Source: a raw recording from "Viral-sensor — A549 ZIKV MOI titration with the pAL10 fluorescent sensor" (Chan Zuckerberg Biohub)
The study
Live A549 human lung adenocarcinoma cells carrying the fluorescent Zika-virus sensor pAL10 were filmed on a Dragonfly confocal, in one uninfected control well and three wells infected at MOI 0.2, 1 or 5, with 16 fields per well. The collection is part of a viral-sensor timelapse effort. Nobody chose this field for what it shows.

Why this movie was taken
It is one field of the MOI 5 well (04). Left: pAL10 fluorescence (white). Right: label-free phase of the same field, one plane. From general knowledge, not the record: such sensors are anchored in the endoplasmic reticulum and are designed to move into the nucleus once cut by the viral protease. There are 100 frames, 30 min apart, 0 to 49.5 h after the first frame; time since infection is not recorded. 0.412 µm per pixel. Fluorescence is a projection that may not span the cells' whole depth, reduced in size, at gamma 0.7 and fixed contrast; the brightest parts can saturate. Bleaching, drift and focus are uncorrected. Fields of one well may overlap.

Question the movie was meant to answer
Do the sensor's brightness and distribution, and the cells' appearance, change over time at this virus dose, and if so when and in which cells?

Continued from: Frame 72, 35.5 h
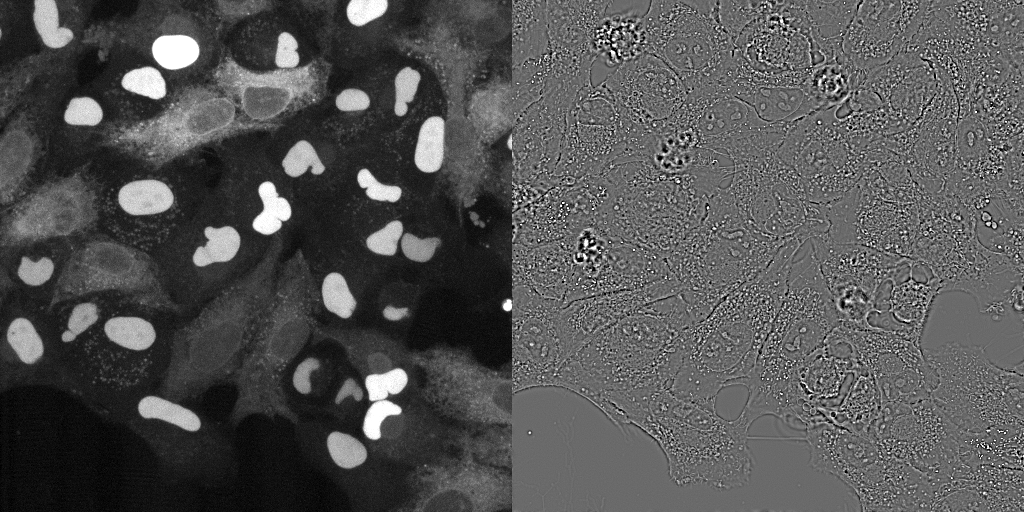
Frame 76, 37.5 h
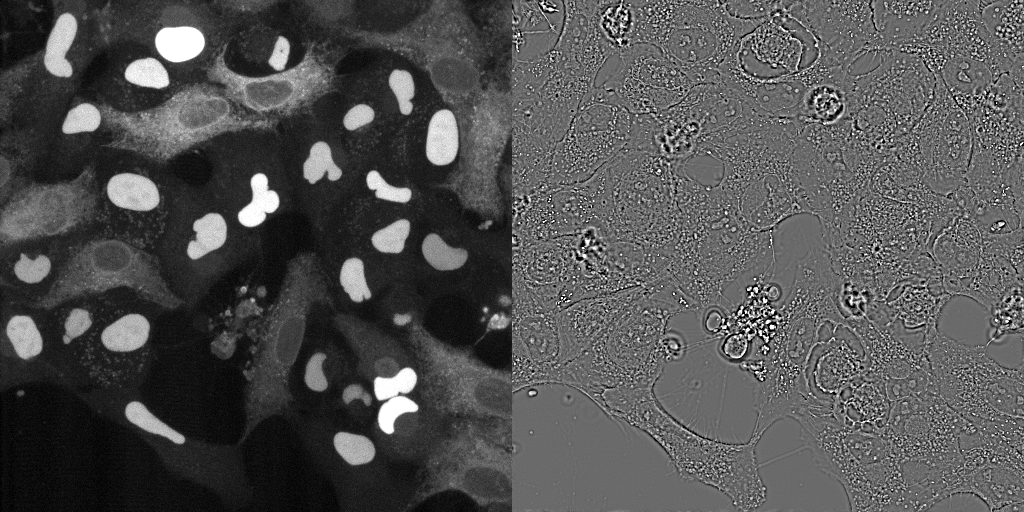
A cell without visible sensor release now dies, so strong nuclear pAL10 is not a prerequisite for death here. In the centre, one of two adjoining elongated cells keeps a rimmed nucleus, no brighter than its reticular cytoplasm, until 36.5 h. By 37 h it has collapsed into labelled blebs, which scatter by 37.5 h, suggesting apoptosis. It may have been infected with protease activity below detection, harmed by neighbouring infection, or dying independently of virus. My link between release and loss therefore remains an association.

Its collapse opens a wide gap crossed by thin strands, probably retraction fibres. The surviving partner narrows but keeps its dark, rimmed nucleus, while a responder at the gap's lower border stretches along it. At the right edge, by contrast, neighbours partly close the older gap.

The contracted responder near the top develops broader clear spaces around its granular body, so vacuolation or detachment is progressing there. The bright daughters remain uncut.

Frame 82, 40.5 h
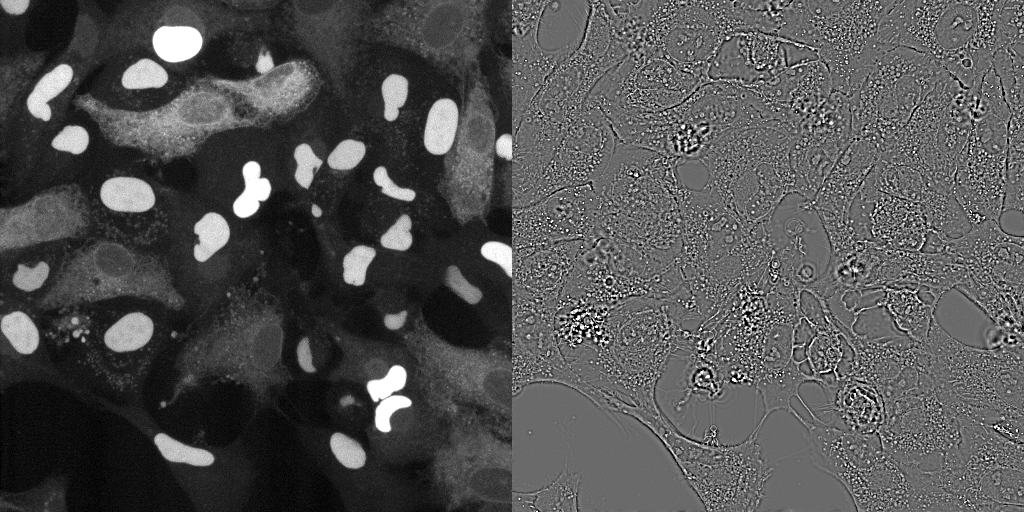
One more cell with released sensor is lost, while another contracts sharply. Left of centre, a small filled nucleus fades by 39 h, and by 39.5 h its place holds labelled blebs above a granular mass in phase, suggesting apoptosis. In the vacuolated group near the free edge, a lobed nucleus shrinks to a small spot by 40–40.5 h as phase shows its cell body tightening into a granular sphere. This could be early death or a deep contraction that hides the nucleus; the cell has not broken up.

Right of centre, another responder's nucleus draws out one lobe by 38.5 h. It stays joined by a thin neck at 39–40 h and looks separate by 40.5 h, without cell breakup. Pulling by the cytoskeleton could do this, leaving a micronucleus-like fragment.

The dead central cell's surviving partner withdraws its upper process and spreads sideways, reopening one gap while covering cleared ground. One bright daughter compacts, and its nuclear rim blurs by 40–40.5 h; overlying ER could hide it, so cleavage is not established.

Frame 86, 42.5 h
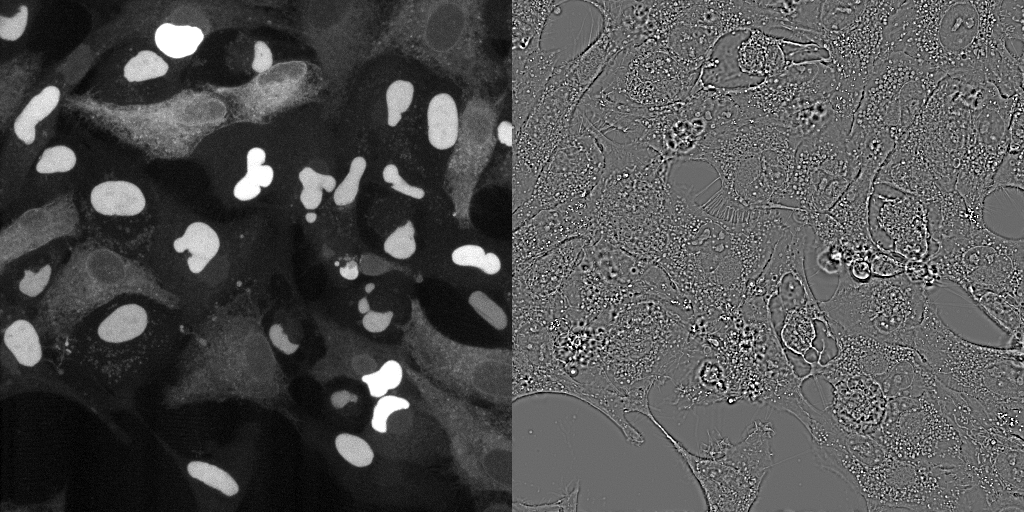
Another cell with released sensor dies, this time with its dismantling visible step by step. Right of centre, a notched, filled nucleus persists until 41 h. By 41.5 h it has condensed while pAL10 spreads dimly through a blebbing cell body; by 42.5 h the body has shrunk beside a small bright remnant. Apoptosis probably condenses the nucleus and makes its envelope leaky before the cell collapses.

The contracted cell near the free edge survives: by 41 h its granular sphere has flattened and a crescent nucleus holding pAL10 is visible again, so that contraction was reversible. A nearby nucleus also spreads as its cell relaxes, showing separate-looking lobes around a rounded dark zone by 42–42.5 h.

The sheet keeps loosening. The free-edge bridge thins by 41.5 h and appears parted by 42.5 h, while a central gap widens across retraction fibres. The compact bright daughter's nuclear rim is distinct again, so its earlier blurring was not cleavage.

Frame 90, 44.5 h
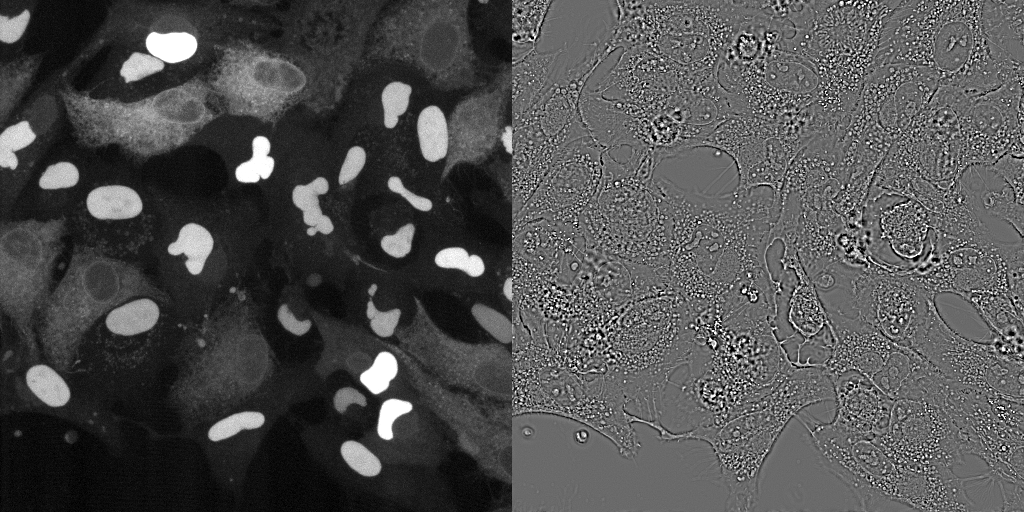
Two more cells with released sensor are lost, while neighbours repair much of the damage and an uncut cell enters mitosis. At the left, a small notched nucleus shrinks to a jagged outline by 43 h and is gone by 43.5 h, leaving a gap that uncut cells largely cover by 44.5 h. Near the top, the long-vacuolated responder loses its nucleus between 43 and 43.5 h and becomes a compact granular mass, so its contraction probably ended in death, unlike the free-edge cell that re-flattened. One bright daughter spreads into the vacated space, still rimmed and uncut. Beside it, a dim cell with a dark, rimmed nucleus until 44 h loses the rim by 44.5 h, and dark, branching strands appear in its sensor. These are probably condensed chromosomes excluding ER, so this uncut cell is still cycling.

The last dying cell's diffuse body thins to a streak and fades. At the free edge, the stretched responder draws its nucleus back toward the sheet and spreads sideways, apparently rejoining its neighbour by 43.5 h.

Right of centre, the nucleus with a separate-looking lobe appears as one beaded chain at 44.5 h. The lobe was probably still tethered, which weakens my micronucleus suggestion. The remaining holdouts show no clear cleavage.

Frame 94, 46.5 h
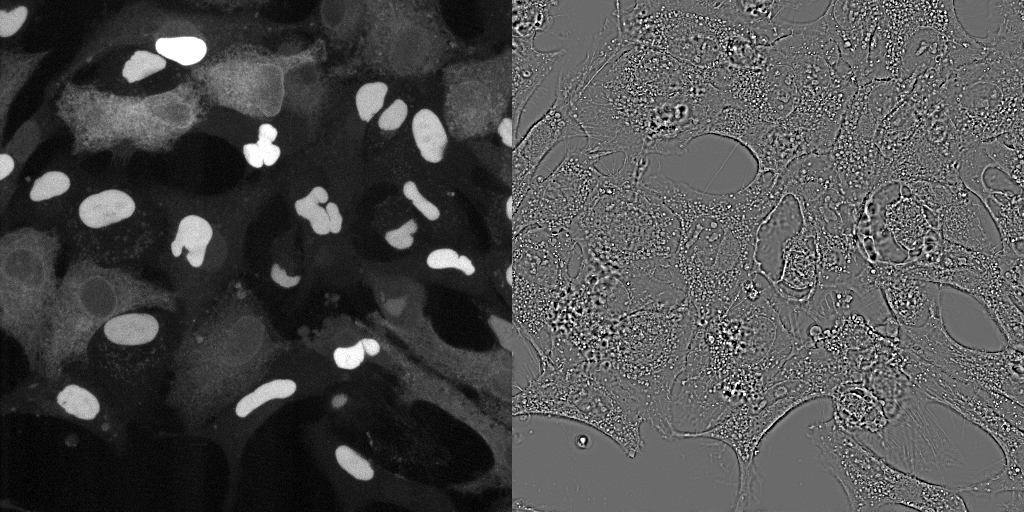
Damage near the free edge turns abrupt between 46 and 46.5 h, when several neighbouring cells with released sensor fail almost together. Beside the vacuolated cells, the bent lower nucleus of a very bright, closely stacked pair persists through 46 h and is then gone, its cell replaced by bare ground crossed by retraction fibres, so the cell has probably died or detached. Its partner's nucleus condenses and gains a rounded lobe as its faintly labelled cell body shrinks and blebs, suggesting apoptosis. The nearby crescent nucleus shrinks to a small spot as its cell tightens again into a granular sphere, so its recovery was temporary. Slightly inward, a notched nucleus fades as pAL10 spreads through the cytoplasm; its envelope has opened, fate unknown. Shared infection timing or lost mutual anchorage could explain the cluster.

Elsewhere, uncut cells stay healthy enough to divide. The dim cell beside a bright daughter shows a dark central chromosome zone at 45 h and two daughters by 45.5 h, their nuclei darker than their cytoplasm. A responder's nucleus travels toward a neighbour near the upper right, showing cells still move. The beaded nucleus folds without breaking up. The bright daughters remain uncut.

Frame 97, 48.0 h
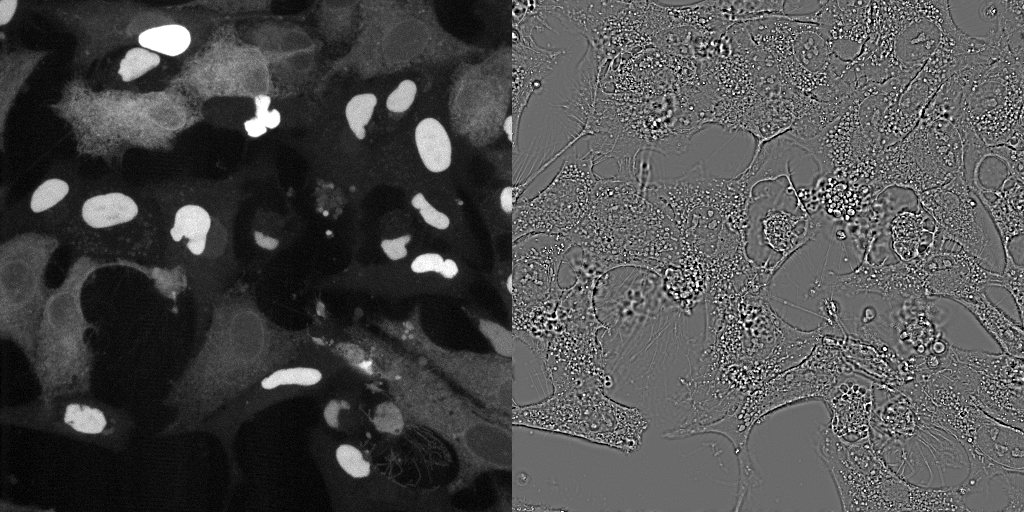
The failure of cells with released sensor now spreads inward, opening two large gaps. At the left, an oval nucleus leaks at 47 h: it dims by about a fifth while diffuse pAL10 around it roughly doubles. By 47.5 h the cell is gone, leaving labelled blebs and bare ground crossed by retraction fibres. The nuclear envelope probably became permeable shortly before apoptosis-like collapse. Right of centre, the folded, beaded nucleus is intact at 47 h, breaks into separate globules at 47.5 h, and by 48 h leaves faint remnants in a blebbing mass. Its long-standing lobes thus ended in true fragmentation.

Near the free edge, the condensed partner breaks up by 47 h, a shrunken, granular labelled body stands on the retraction fibres left by the missing cell, and the cell whose nucleus had opened becomes a granular body, so this group has probably died. The tightened crescent-nucleus cell shows a broader crescent again by 47.5 h, making that contraction reversible once more.

At the left gap, the uncut neighbour bends into an arched process under apparent tension, its nucleus still rimmed. The bright daughters also remain uncut.

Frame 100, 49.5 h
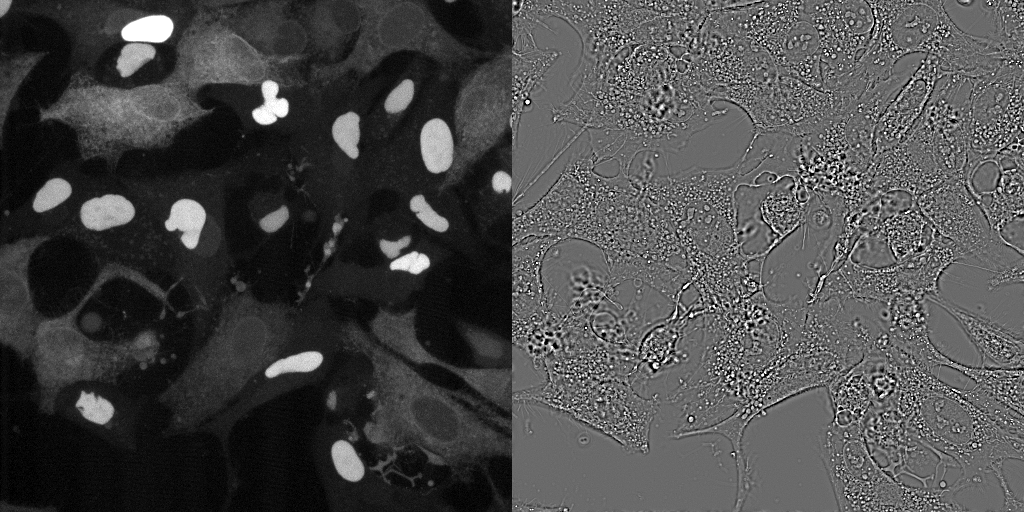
The burst of cell loss eases: no further nucleus clearly filled with sensor breaks up, while survivors reshape around the last deaths. Near the free edge, the opened-nucleus cell shrinks to small labelled blebs, confirming its death. The crescent nucleus there dwindles again to a spot, its outcome open. Beside them, an uncut cell moves its rimmed nucleus inward by 49 h and spreads over ground cleared by the fragmented partner.

The beaded-nucleus cell's blebs scatter and line up along thin strands, probably left-behind retraction fibres, while finer fibres near the free edge coarsen into branched, beaded threads. At the left, the uncut cell's arched process bends and branches as a second gap opens behind it, suggesting lost anchorage or continued pulling.

The bright daughters remain rimmed and uncut to the end. Over the movie, release begins near 10 h, spreads asynchronously and usually precedes death, yet many responders survive. Two uninfected fields keep dark, rimmed nuclei and a thickening sheet over the same 49.5 h, which supports a viral cause, though infection itself is not labelled.

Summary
PAL10 probably starts anchored in the ER, and cleavage by the Zika protease should let its fluorescent part enter the nucleus. At 0 h the sensor filled a reticular cytoplasm around dark, rimmed nuclei, and cells divided normally. Nuclei began to match or exceed their cytoplasm around 10 h. The first reached about twice its brightness by 13 h, and most of the sheet had followed by 17.5 h. Laggards converted until about 22.5 h, while a minority stayed uncut to 49.5 h. Responder nuclei became notched or lobed around juxtanuclear masses, a few by 12–13 h and many from about 15 h, probably indented by replication membranes and rearranged cytoskeleton. The first clear responder death came at 18–18.5 h, with further losses around 25–28 h, 34–35.5 h and 39–44 h, and a cluster at 46–48 h. Most looked apoptotic, with shrinkage, blebs and sometimes diffuse sensor first. Other responders passed through mitosis and refilled their nuclei, at about 14–15, 24.5–28, 28.5–30 and 30.5 h. Neighbours closed early gaps, but later losses opened the sheet. One cell without visible release died at 37 h, while another uncut cell still divided at 44.5–45.5 h.

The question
Yes for this field: both the sensor and the cells change. pAL10 moves from cytoplasm to nucleus between about 10 and 22.5 h in most cells, one cell at a time; 0 h against 22.5 h shows this best. Cytoplasmic signal falls as responder nuclei become very bright, though saturation, bleaching and focus limit brightness comparisons. Nuclear lobing, contraction and death usually follow release (32, 40.5 and 49.5 h), but many responders survive, and an uncut cell also died. The bright daughters never convert. Two uninfected fields show no nuclear filling and a thickening sheet through 49.5 h, so virus is the likely cause. One MOI 1 field converts only a minority of its cells by 22.5 h, which fits dose dependence, but one field per dose cannot establish it. Times count from the first frame, not infection.

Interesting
1. Responder nuclei become deeply lobed, and some lobes and whole-cell contractions reverse before death or recovery. In other Zika-infected cells the nucleus bends around a juxtanuclear viroplasm (PMC8699624); replication membranes or cytoskeletal cages could press on it here too. The reshaping is certain, its cause only moderately likely. Live ER and lamin markers, NS3 or dsRNA staining, and microtubule disruption would test it.

2. At least three responders, probably four, finished mitosis, and their daughters' nuclei refilled within about an hour or so. Released fragment probably survives division and is re-imported, so infected cells might pass on infection and a positive signal without new cleavage. I am confident of the divisions at 14–15, 28.5 and 30.5 h, less of the upper-left one, whose sister appears at the field's edge, and less of the mechanism. Adding a protease inhibitor just before mitosis, then staining daughters for viral protein, would separate inheritance from fresh cleavage.

3. Uncut cells persist among responders, including both bright daughters for 26 h, and some still divide. They may have escaped infection or suppressed it through interferon, which protects A549 cells from Zika-induced apoptosis (PMC7349056). Too much sensor for cleavage to show is less likely, because the brightest compact cell at 0 h was among the early converters. The persistence is clear, the reason unknown. Viral RNA and interferon-response staining, interferon-pathway blockade, and matching by sensor level would distinguish these.

